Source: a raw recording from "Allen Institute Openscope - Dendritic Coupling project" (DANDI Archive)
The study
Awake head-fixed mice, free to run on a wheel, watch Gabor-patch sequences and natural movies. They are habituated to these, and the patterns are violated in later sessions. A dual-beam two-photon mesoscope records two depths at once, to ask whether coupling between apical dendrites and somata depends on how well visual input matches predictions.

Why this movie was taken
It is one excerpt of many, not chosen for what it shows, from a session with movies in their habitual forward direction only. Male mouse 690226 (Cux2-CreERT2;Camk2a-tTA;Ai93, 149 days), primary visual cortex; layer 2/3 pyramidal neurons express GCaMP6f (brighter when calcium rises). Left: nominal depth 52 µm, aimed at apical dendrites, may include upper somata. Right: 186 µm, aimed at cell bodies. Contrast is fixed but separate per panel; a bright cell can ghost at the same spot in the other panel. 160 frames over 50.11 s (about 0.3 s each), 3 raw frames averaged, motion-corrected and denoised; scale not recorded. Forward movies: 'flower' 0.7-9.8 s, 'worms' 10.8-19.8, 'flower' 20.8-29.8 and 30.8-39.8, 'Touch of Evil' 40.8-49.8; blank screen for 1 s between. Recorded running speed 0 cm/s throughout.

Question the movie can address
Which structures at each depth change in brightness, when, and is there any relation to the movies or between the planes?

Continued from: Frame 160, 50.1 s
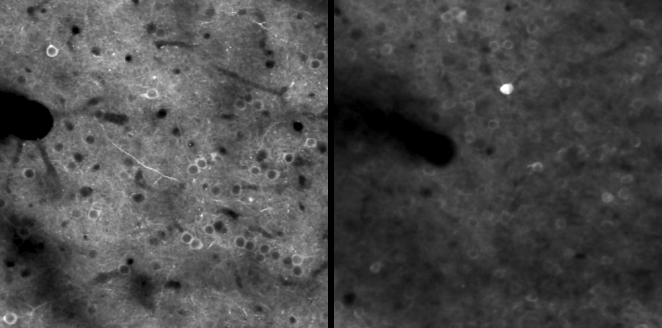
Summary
Layer 2/3 pyramidal neurons combine visual input near the soma with contextual input on apical tufts; spikes and dendritic events admit calcium, which GCaMP6f reports. Activity stayed sparse while the mouse sat still, passing between small groups of cells as most neighbours remained near rest. During 'flower', a shallow soma, clustered deep somata and a neuron beside a vessel shadow activated in turn (1.6-3.5, 21.4-23.6 and 31.5-33.7 s), followed by a forked dendrite and later cells that also recurred. Separately, a long dendrite and scattered beaded segments loaded together repeatedly (1.6, 11.7, 13.9, 19.5-20.8, 23.0, 30.6, 41.0, 44.1, 49.2 s), with no consistent deep partner. Neuropil in both planes dimmed by about 2-4% in every blank. Individual upper-layer somata loaded strongly while touching neighbours stayed quiet (18.3-19.2, 36.6-37.8 s). Thin processes often emptied before somata, probably because they have more membrane per volume. One deep soma stayed bright throughout, and a bright soma at the matching place was present six days earlier, so indicator overload or poor health is likely.

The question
Partly answered. Shallow somata and dendrites, and deep somata, brighten for roughly 0.3 s to a few seconds. Movie relation: the 'flower' presentations resemble one another most in their first 3 s (population correlation about 0.8 shallow, 0.6-0.8 deep), less in the middle (0.5-0.7 and 0.1-0.2) and end (0.1-0.3 in both), whereas 'flower' and other movies correlate near zero. Visual drive is therefore likely, including some late cells (a deep soma 6.1-6.3 s after each onset). Sparse, time-locked episodes are known from V1 responses to natural movies [PMC8397750]. 'Worms' and 'Touch of Evil' play once, so they cannot test locking. Coupling: one deep soma lit only twice (25.5-26.2 and 35.6-36.2 s), each time with a forked shallow dendrite roughly above it. This is the best pairing, but no trunk is visible and both could share visual drive. The tuft and soma at 8.5 s paired once; other candidates fail on repetition (44.1 s) or timing (45.4-47.0 s). With only habitual movies, dependence on prediction is untestable here.

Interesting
1. The widespread set's strongest event in each cycle falls within about 1 s of a movie's start, yet three of the five began before it. Arousal around the blank or expectation could explain this; five cycles are few, so confidence is low to moderate. Its core segments correlate at 0.9 or more, as within single layer 5 tufts [PMC6974354], but one beaded branch follows partly its own course, suggesting a second neuron or uneven invasion. Test: trace branches in a volume stack, vary the blank length and record pupil size.

2. The forked dendrite's upper branch lights alone in all three 'flowers' (3.5-5.4, 24.3-25.2, 34.4-35.0 s); its apparent sisters join only in the second and third, and only then does the deep soma light. A branch-restricted event followed by somatic spikes fits. In slices, layer 2/3 branches can differ in calcium entry during backpropagating spikes [PMC8979587]. Confidence is moderate for the timing, low for the wiring, because dendrites of two cells could cross. Test: sparse labelling, faster imaging and many repeats.

3. Neuropil dims in both planes during each blank, probably reflecting withdrawn visual drive to many fine processes. Confidence is moderate, because it also fluctuates during movies. Test: longer blanks and constant grey screens of matched luminance.

